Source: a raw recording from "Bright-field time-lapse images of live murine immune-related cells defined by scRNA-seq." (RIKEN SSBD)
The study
Single live mouse cells were filmed in bright field, then isolated by an automated cell picker and profiled by single-cell RNA sequencing, which gave each cell its type. One set covers three cell lines (T cell, leukemia, hematopoietic progenitor); the other covers primary blood CD4+ T, CD8+ T and B cells.

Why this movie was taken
It is one of many recordings that pair a live cell's appearance with its sequenced type; it was not chosen for any event. It shows one cell assigned to the T cell line, from a mixture of the three lines (inferred from the file name). Greyscale transmitted light, one focal plane, 20x objective; there is no fluorescent marker, and brightness depends on optical contrast and focus. 30 frames, 1 min apart, 0 to 29 min. The field is a 32 x 32 µm crop, enlarged 4x (0.08 µm per pixel as shown; original 0.32 µm), so fine detail is limited. The crop appears re-centred on the cell in each frame (inferred), so travel cannot be read. No treatment or stimulus is recorded; medium, temperature and substrate are unknown.

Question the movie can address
What do the cell's outline, size and internal texture look like over 29 min, and do they change?

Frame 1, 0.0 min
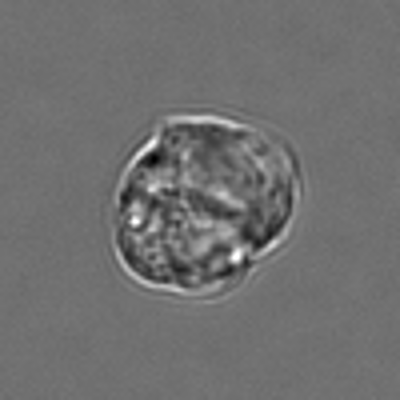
The subject is a single mouse cell later assigned by its RNA to a T cell line, filmed live among leukemia and progenitor line cells. Cultured lymphoid cells typically have a large nucleus in a thin shell of cytoplasm holding mitochondria, vesicles and sometimes lipid droplets. A contractile actomyosin cortex beneath the membrane normally keeps such cells round, and local changes in cortical tension or membrane attachment let them bulge, bleb or crawl. With no stimulus recorded, the movie asks how much this surface and interior rearrange unprompted over half an hour.

The cell now appears intact but not at rest as a simple sphere. It is about 15 µm across, large for a lymphocyte but plausible for a proliferating line, and its sharp, continuous margin argues against gross rupture. Two notches on roughly opposite sides divide the outline into broad lobes, and beside one notch a smooth, organelle-poor bulge suggests membrane lifted ahead of the granular cytoplasm, perhaps a bleb or blunt protrusion. Compact, highly refractile granules near the edge are probably lipid droplets or vesicles. I cannot trace the nucleus confidently; the smoother region in one lobe is a candidate. The notches could also mark a division furrow or two overlapping cells, which one frame cannot settle.

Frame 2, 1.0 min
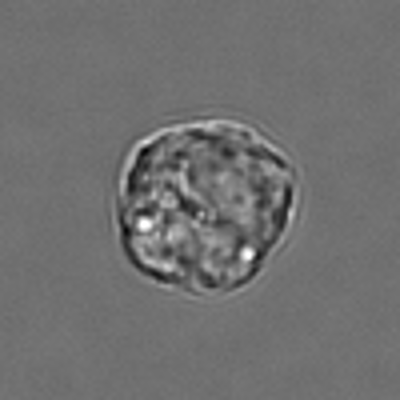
The cell has rounded up within a minute, smoothing its surface as the cortex beneath the membrane probably pulled the lobes back together. The notch at the upper left margin is gone, the opposite one is now only a shallow dent, and the clear bulge beside it has flattened or filled with granular cytoplasm. That reversal suits a short-lived bleb or blunt protrusion being retracted, since in other cells actin and myosin reassemble under a bleb and draw it in over about a minute. It weakens the furrow idea, because a division furrow would normally deepen. A blunt corner at the right margin shows the surface is still uneven.

The two refractile granules keep nearly the same places, so the interior was not wholesale remixed. The smoother region in the upper right persists beside a curved boundary, strengthening it as a candidate nucleus. Sharper granules and a darker inner rim may partly reflect a focus shift or cell tilt, which could also hide a notch.

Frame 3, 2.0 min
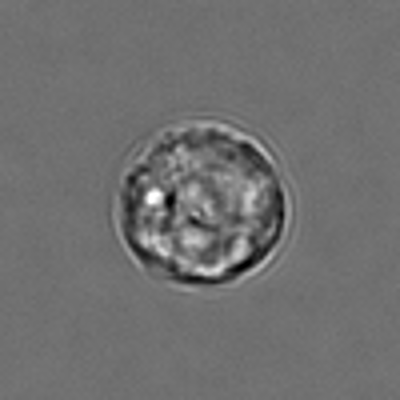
The cell continues to round up, now approaching a smooth disc about 13 µm across. The remaining dent and the blunt right corner are gone, leaving only faint flattening at the lower left and a slight angle at the upper left. Cortical tension probably drew in these irregularities. The slightly smaller profile fits a more compact shape and need not mean volume loss. With no furrow at either former notch, division looks still less likely.

The interior, however, has shifted more than in the previous minute. The left granule lies about 2 µm from its earlier position, with a new dark spot beside it, while the right granule is no longer distinct. Cytoplasmic flow, motor transport or rolling of a loosely attached cell could all do this. Partial rolling seems plausible because the wider texture changed too, but a focus change could also hide a granule. The smooth candidate nucleus is harder to delimit, so its identification is now weaker.

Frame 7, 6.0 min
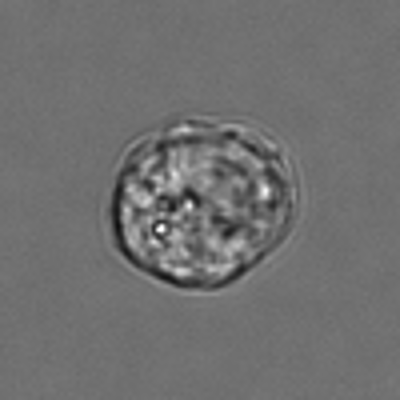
The cell's rounding was only a pause, because within four minutes its surface is protruding again. The top margin sharpened to a point by 4 min and carried a small knob about 1 µm long at 5 min, while a blunt, organelle-poor bulge pushed out on the right. By 6 min the knob has been reduced to a low cap and the bulge has merged into a broader right side, making the cell about 14 µm wide. A dark line now runs inside a pale rim along the top and upper right. That fits blebs lifting off an older cortex, or thin actin-driven ruffles, and bright field cannot separate the two.

Protrusions lie mainly on the upper and right margins while the left and lower margins stay smooth, hinting at weak polarity, though travel cannot be read. Granules are mostly on the left, leaving the upper right smoother, so the candidate nucleus there regains some support. The sharp lower-left granule cannot be matched reliably to the earlier one, as the interior changed every minute through transport, rolling or focus.

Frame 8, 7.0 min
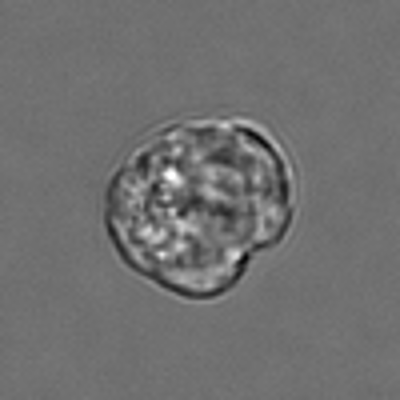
The cell's surface activity has spread to its lower side, where a cleft about 1 µm deep now indents the lower right margin, which was straight a minute ago. The cleft separates a small right lobe from a broader bottom one, whose rim is smooth and organelle-poor. Probably membrane and fluid cytoplasm pushed out on both sides of a patch of cortex that stayed put, though local actomyosin contraction could also have pulled the patch inward. Its one-sidedness and sudden appearance argue against a division furrow.

Meanwhile the top cap and the doubled upper right edge have given way to a nearly single margin, consistent with a bleb or ruffle being reabsorbed, or with tilt. The weak polarity I suggested at 6 min has not held, since protrusion has moved to the margin that was smooth.

Granules remain mostly on the left, although the sharp one cannot be followed. The smoother right half, now partly bounded by a faint arc, still best fits a nucleus.

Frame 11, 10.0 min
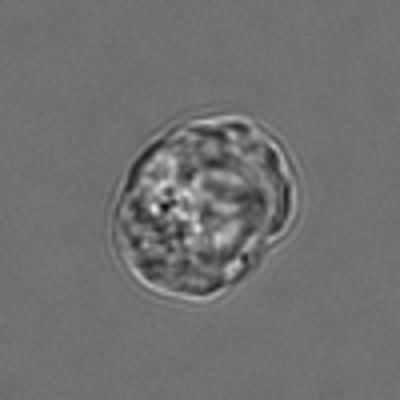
The cell keeps remodelling its surface in short, local cycles, without settling on a front. The lower right cleft closed within a minute, leaving an angular but continuous margin at 8 min. A new notch then set off a left lobe at the upper left by 9 min and had smoothed by 10 min. Indentations that fill this quickly fit local cortical contraction or blebs on either side, and further weaken the division idea.

By 10 min a clear, organelle-poor crescent, up to about 2 µm wide, caps the right side outside a curved inner line and ends in a step near the former cleft. Probably membrane has lifted or a blunt protrusion has spread there; an overlapping fold is possible, and focus clearly shifted too.

Inside, order persists: granules, including one compact spot tentatively followable from 8 min, stay left of the smoother region. This argues against large-scale rolling and suits an off-centre nucleus with organelles beside it, as in many lymphocytes. However, the right-hand arc could be older cortex rather than the nuclear edge.

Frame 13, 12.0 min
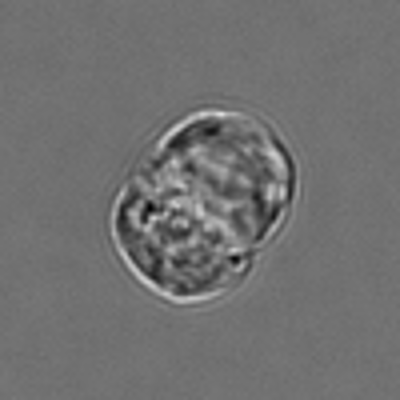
The cell is developing a waist, with a granule-rich lower left lobe and a smoother upper right lobe. The crescent's clear double edge has mostly blended into the right side by 11 min, as the top rounds outward. By 12 min that bulge reaches the upper left and ends in a shoulder, leaving a shallow indentation opposite the lower right notch, which has lasted since 10 min. A compact dark spot stays beside that notch, suggesting a locally anchored fold or organelle there, next to a small rounded bump.

Cortical contraction between two expanding lobes could produce this shape, and in other lymphocytes such constrictions occur during amoeboid crawling. The opposed notches reopen the division and overlapping-cell ideas that I had weakened, but the unequal contents and lack of two clear nuclei favour surface remodelling.

The dark granules on the left cannot be followed as one moving organelle. Two lay about 2 µm apart at 11 min, and at 12 min only the outer one has a strong counterpart, in nearly the same place, while the inner one has faded, probably by leaving focus. The granular side stayed distinct, so wholesale rolling remains unlikely, but no local transport is shown.

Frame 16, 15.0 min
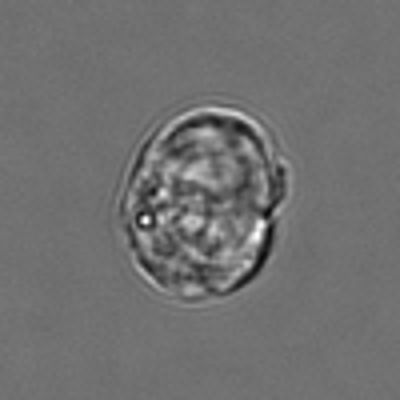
The cell has lost its two-sided waist but keeps one lasting constriction on the right, so it is still remodelling rather than dividing. The left indentation had nearly smoothed by 13 min, as expected if cortical tension relaxed there or cytoplasm refilled it, and this weakens the furrow idea again. By 15 min the upper lobe has narrowed, leaving a thin, clear flap about 4 to 5 µm long just above the right notch. It is probably a collapsing bleb or membrane fold left outside as the cell body drew in, though a new ruffle is possible.

The notch and the long axis both turned counterclockwise, by roughly 20 to 25°, mostly after 13 min. The interior pattern turned about 10° the same way from 13 to 14 min and may have continued, which favours an in-plane swivel over uneven lobe growth alone. The dark spot beside the notch weakened and lay about 1 µm from its former place at 13 min, and only a faint spot remained near the notch at 14 min, so my anchored-organelle idea has lost support.

The smooth upper region, now bounded below by a dark arc, remains the best nuclear candidate. A ringed granule on the left is probably a lipid droplet or vesicle that has come into focus.

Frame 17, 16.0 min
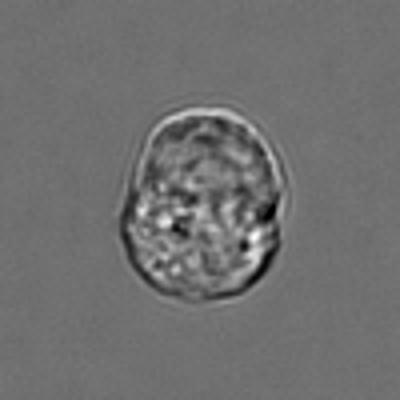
The cell has taken back the thin flap above its right notch within a minute, while an asymmetric waist re-forms. That quick loss fits a bleb or membrane fold being drawn in, or the upper lobe expanding to meet it. A dark patch now lies just inside the notch, possibly leftover folded membrane. A shallow shoulder has appeared on the left at about the same level, so a narrower, smoother upper dome sits above a broader, granular lower lobe. The waist lost by 13 min is therefore recurring, probably through renewed cortical constriction or swelling of the lower lobe, but it is too shallow and its contents too unequal to suggest division.

The dome's rim is pale and the lower rim dark, suggesting that the lobes lie at different heights, so tilt may exaggerate the shoulder. The ringed granule has left view or focus, and granules now spread across the lower half. The smooth dome still suits a nucleus, although the arc beneath it has broken up and its edge remains uncertain.

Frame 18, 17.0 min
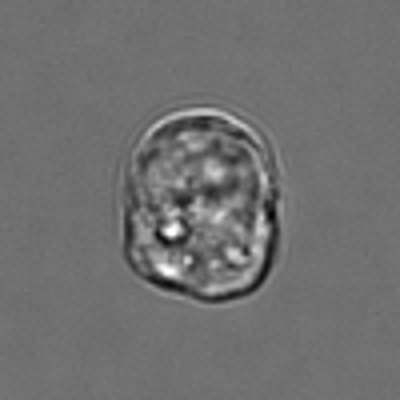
The cell has again relaxed its waist, filling out the left shoulder and nearly closing the right notch that had persisted since about 10 min. The dark patch there has shrunk to a thin streak along the margin, as expected if a fold opened out or cytoplasm refilled it. Above it, a clear, organelle-poor crescent about 1 to 1.5 µm wide now lies outside a curved inner line. This resembles the 10 min crescent and probably marks another shallow bleb or blunt protrusion over older cortex, although overlapping membrane could look similar. The lower left margin meanwhile flattened into a shallow dent, suggesting local cortical contraction there.

A bright, dark-ringed granule stands out on the left, within about 1 µm of a bright-and-dark pair at 16 min. The earlier ringed granule may therefore have defocused rather than left; a lipid droplet or vesicle remains plausible. Broken dark patches again separate the upper region from the granules below, but it is now mottled, so its nuclear identity remains tentative.

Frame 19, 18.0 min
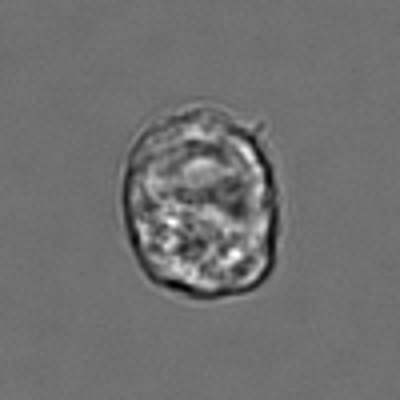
The cell is drawing in its surface on two sides, which makes it more compact and egg-shaped. The clear crescent along the upper right has given way to a single sharp edge, as expected if cortex re-formed beneath a shallow bleb and pulled it back. A thin spike about 1 µm long now projects from that edge. It is probably a membrane remnant or retraction fibre left as the crescent collapsed, although a new filopodium is possible. The lower left corner has also moved in by about 0.5 to 1 µm, consistent with the local contraction suggested a minute ago. Only a small break in the right margin marks the old notch.

The interior kept its general arrangement while the surface changed, turning only about 10° counterclockwise, so this reshaping was mostly local to the cortex. The bright, ringed granule is no longer distinct, and since smaller spots lie within about 1 µm of its place, defocus explains its loss better than travel. Granules still fill the lower half, and above them a smoother oval patch is framed by dark bands. This renews some support for an upper nucleus, but the bands need not be its envelope.

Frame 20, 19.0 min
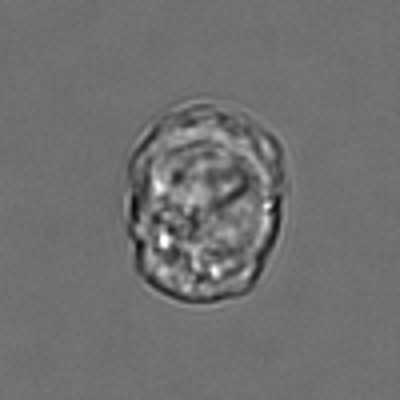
The cell has returned to pushing its surface outward at the upper right, only a minute after a crescent was drawn in there. A clear, organelle-poor bulge about 5 µm long and 1 to 1.5 µm wide now lies outside a curved inner line, probably membrane lifted from older cortex or a blunt actin-driven protrusion. It occupies the site of the thin spike, so the spike may have been the edge of an emerging fold rather than the retraction remnant I favoured. A fainter double margin at the upper left suggests a similar, shallower lift, though tilt could contribute.

The lower half meanwhile reshaped: its right corner moved in by about 1 µm while the lower left dent rounded out, consistent with contraction shifting around the cortex and cytoplasm being displaced. A small new notch interrupts the left margin.

Bright granules remain low and to the left, but the smooth upper oval has gone and a dark oblique streak crosses its neighbourhood. The smoothest area is now on the right, so nuclear position remains uncertain; rotation, deformation or focus could explain this.

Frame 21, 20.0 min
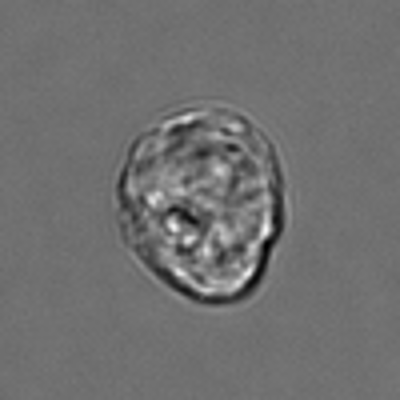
The cell is redistributing its contents again, drawing in the lower left while swelling at mid-left, so the body now tapers toward the bottom. The lower left margin moved in by about 1 to 1.5 µm and straightened, while the flank above it pushed out by nearly 1 µm and absorbed the small notch. Cortical contraction displacing cytoplasm into a softer neighbouring patch could do this, though slight rolling could too. Part of the expanded flank has a faint edge, suggesting thin cytoplasm or tilt.

The upper right bulge has flattened into a smoother contour, but its curved inner line partly remains, so retraction looks incomplete. A step still indents the lower right margin.

Granules remain on the left, where two bright spots now lie beneath a dark curved band. They may be vesicles or lipid droplets beside a membrane fold, but cannot be matched confidently to earlier granules. The oblique streak is gone, so it was probably a transient fold or focal feature; the mottled upper region still gives no clear nuclear edge.

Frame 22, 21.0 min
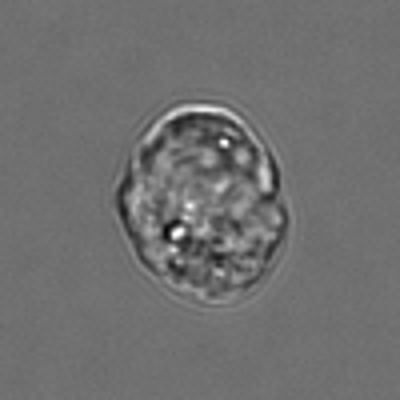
The cell has rebuilt an asymmetric constriction, with a broad, pale-rimmed upper dome over a granular lower body, much as at 16 min. On the right, a small rounded lobe has filled the old step, and a sharper notch now sits about 3 to 4 µm higher, at the lobe's upper edge. Cytoplasm probably swelled into a weak patch of cortex below a restrained one. A notch sliding along the surface or an in-plane swivel is possible, but the left flank shows no matching turn. That faint-edged flank has drawn in by about 0.5 µm, leaving a clearer margin.

The bright, dark-ringed granule lies within about 1 µm of a bright spot at 20 min and is probably the same lipid droplet or vesicle. The dark band beside it then was more likely that granule's optical edge than the membrane fold I proposed. A second bright granule has appeared high on the right, near an earlier dark spot, so refocusing may explain it. The mottled region between them still lacks a clear nuclear boundary.

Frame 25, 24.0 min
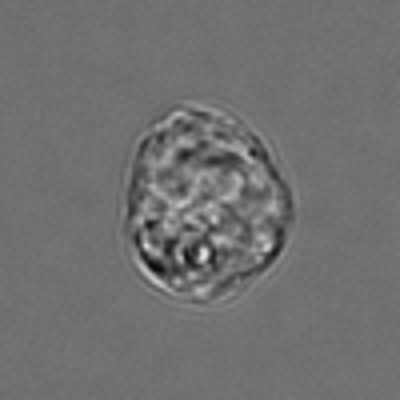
The cell has again undone its constriction, and two further clear bulges have come and gone. The right notch vanished by 22 min as the flank filled into a smooth curve, probably through relaxation of the restrained cortex and inflow of cytoplasm. By 23 min narrow, organelle-poor crescents lay outside inner lines at the upper and lower right. By 24 min the upper one had blended into a straighter, more textured margin, while the lower one had given way to a shallow dent. Refilling of one bleb or fold and retraction of the other would fit. Overall size barely changed, so this is mainly redistribution.

A smooth, rounded region bounded by an arc appears in the upper centre at 22 to 23 min, and a similar dark arc remains at 24 min. This is better support for an upper nucleus, though a nuclear fold or overlying membrane is possible. Granules stay mainly below it. The ringed granule now near the bottom better matches a second one seen at 22 min than the earlier left granule, which faded, perhaps through defocus.

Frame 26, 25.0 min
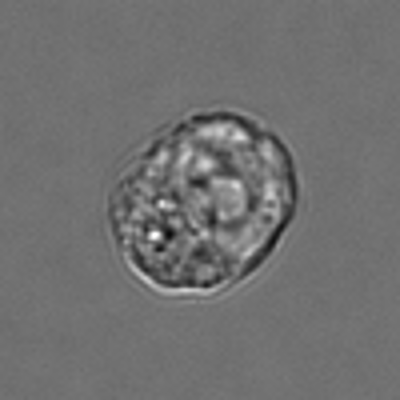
The cell has changed its long axis within a minute, from nearly upright to running from lower left to upper right. The bottom drew in by about 1 µm, while the mid-left and upper right flanks pushed out by about 1 to 2 µm. The lower right dent gave way to a straight margin. An in-plane, clockwise swivel of a loosely attached cell could explain much of this: the brightest granule, if it is the same one, moved about 4 µm from bottom to lower left. Local contraction pushing cytoplasm into softer flanks probably contributes, since the upper left has also flattened and a small new notch marks the upper right.

Granules now gather on the left, opposite a smooth, rounded patch that probably continues the pale arc seen a minute ago. At about 3 µm across, it is too small for a whole lymphoid nucleus, so the arc I used as nuclear support may instead outline a nucleolus, nuclear fold or vacuole. The larger, smoother right half remains a plausible nuclear site.

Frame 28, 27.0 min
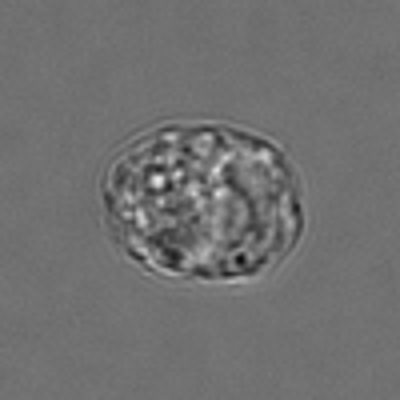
The cell smooths its surface and swivels clockwise, mostly in the last minute, settling into a nearly horizontal oval of about 16 by 12.5 µm. At 26 min it was rounder, with the upper right notch gone but a new notch and narrow, clear crescent on the left, probably another short-lived bleb or fold. Both have since disappeared, as expected if cortex pulled the membrane back.

The swivel I suggested at 25 min now has better support. Two bright granules on the left kept nearly the same places until 26 min, then a similar pair rose, while a dark spot on the right moved toward the bottom. If these matches are right, opposite sides turned the same way by about 40 to 50°, favouring loose attachment and whole-cell rotation over independent organelle transport. Elongation also suggests cortical remodelling.

Granules remain opposite the smoother half. The arc there now bounds a patch about 3 by 5 µm, probably a real internal structure turning with the cell, but whether it is part of the nucleus remains unclear.

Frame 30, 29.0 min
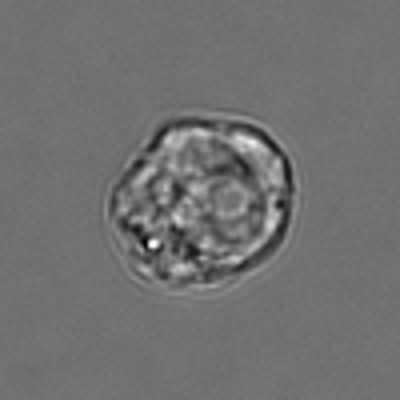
The cell swung back the way it had come, its long axis turning counterclockwise by about 50° by 28 min as it pushed out a broad upper dome with notches on both flanks. The brightest granule on the left and, less certainly, a dark spot on the opposite side turned the same way by about 45°. Loose attachment and whole-cell swivelling, now reversed, therefore fit better than granules drifting alone, although the growing dome also shifted the axis. By 29 min the surface smoothed into an angular body about 14.5 by 13.5 µm, a rapid reversal that again fits local cortical contraction and relaxation rather than division.

The interior now gives the clearest nuclear evidence yet. A smooth region roughly 7 to 9 µm across, edged by a dark arc on the right, encloses a ringed body about 3 µm wide that was already visible at 28 min. This is probably a nucleus with a nucleolus, so the small arc-bounded patch of recent notes was more likely an internal feature than the whole nucleus. A clearer focus may also have helped reveal it. The ringed body lies only about 2 µm from the cell's centre, so its small displacement does not separate turning with the cell from cytoplasm sliding past the nucleus.

Across 29 min the cell repeatedly reshaped without sustained growth, division or a stable front.

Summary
This cell from a T cell line behaves as a soft, contractile body whose surface keeps remodelling around a fairly constant bulk. In other lymphoid cells, an actomyosin cortex sets tension; where it weakens or detaches, cytoplasm bulges out, and renewed contraction draws it in. The cell began lobed and about 15 µm across, then rounded to about 13 µm by 2 min. Protrusions returned by 6 min and a cleft opened at 7 min, closing within a minute. A waist formed at 12 min, and partial constrictions recurred at 16, 21 and 28 min, each relaxing again. Clear crescents, probably blebs or blunt protrusions, appeared at 10, 17, 19 and 23 min and mostly merged or withdrew within one or two minutes, about the time reported for bleb retraction in other cells (PMC4632591). The long axis turned clockwise between 24 and 27 min and swung back about 50° by 28 min, probably by swivelling plus reshaping. Granules usually lay opposite a smoother region, which by 29 min contained a ringed body, probably a nucleus with a nucleolus. The cell did not divide or form a lasting front.

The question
The movie answers this partly. Outline is the clear part: it changed almost every minute, from lobed (0 min) to nearly round (2 min), cleft (7 min), upright and elongated (17 and 21 min) and angular (29 min). Size showed no sustained trend: the profile area fell by 10 to 15% as the cell rounded, recovered by 7 min and then varied by only about 2% around its mean, staying roughly 12 to 16 µm across, but one focal plane cannot give volume. Internal texture also changed, with granules appearing, fading and shifting, yet a granular side and a smoother side recurred. Focus, tilt and rotation are mixed into those changes, so organelle movement is uncertain. The nucleus is clearest at 28 to 29 min; earlier arcs in the smoother half are only suggestive. Re-centring hides any migration.

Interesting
1. Notches recurred on the right or lower right flank (0, 7, 10 to 16 and 21 min), though others opened on the left or upper left. From 12 to 16 min the right notch and the long axis turned the same way, as if the notch were fixed to the cell. This could mark a stiffer cortical patch or lasting membrane–cortex attachment. Confidence is low to moderate, because its identity between episodes cannot be tracked. Imaging labelled actin, myosin and membrane in 3D, then inhibiting myosin, would test it.

2. Granules usually clustered opposite the smoother region despite constant reshaping, suggesting an off-centre nucleus with organelles gathered beside it, perhaps around the centrosome, which in resting lymphocytes is tethered to the nucleus (PMC4802043). I am moderately sure of the asymmetry but unsure of its cause. Nuclear, centrosome and lipid or lysosome dyes, with microtubule depolymerisation, would show whether the arrangement is actively maintained.

3. The cell kept deforming without a recorded stimulus or lasting front. Three other cells of this line from the same set also made and lost notches or bulges over 29 min without dividing or settling on a front, so the behaviour is probably shared by the line or by the recording conditions rather than peculiar to this cell. It could be intrinsic cortical activity, amoeboid motion with poor adhesion, or stress from handling. Blebbing itself is not proven: T cells are usually thought to move with actin-driven lamellipodia or filopodia, and primary T cells switched to blebs when Arp2/3 was reduced (PMC7028084). I am confident in the deformation, not its cause. Uncropped tracking on adhesive and non-adhesive surfaces, with viability dye, labelled actin and controlled temperature, would separate these.

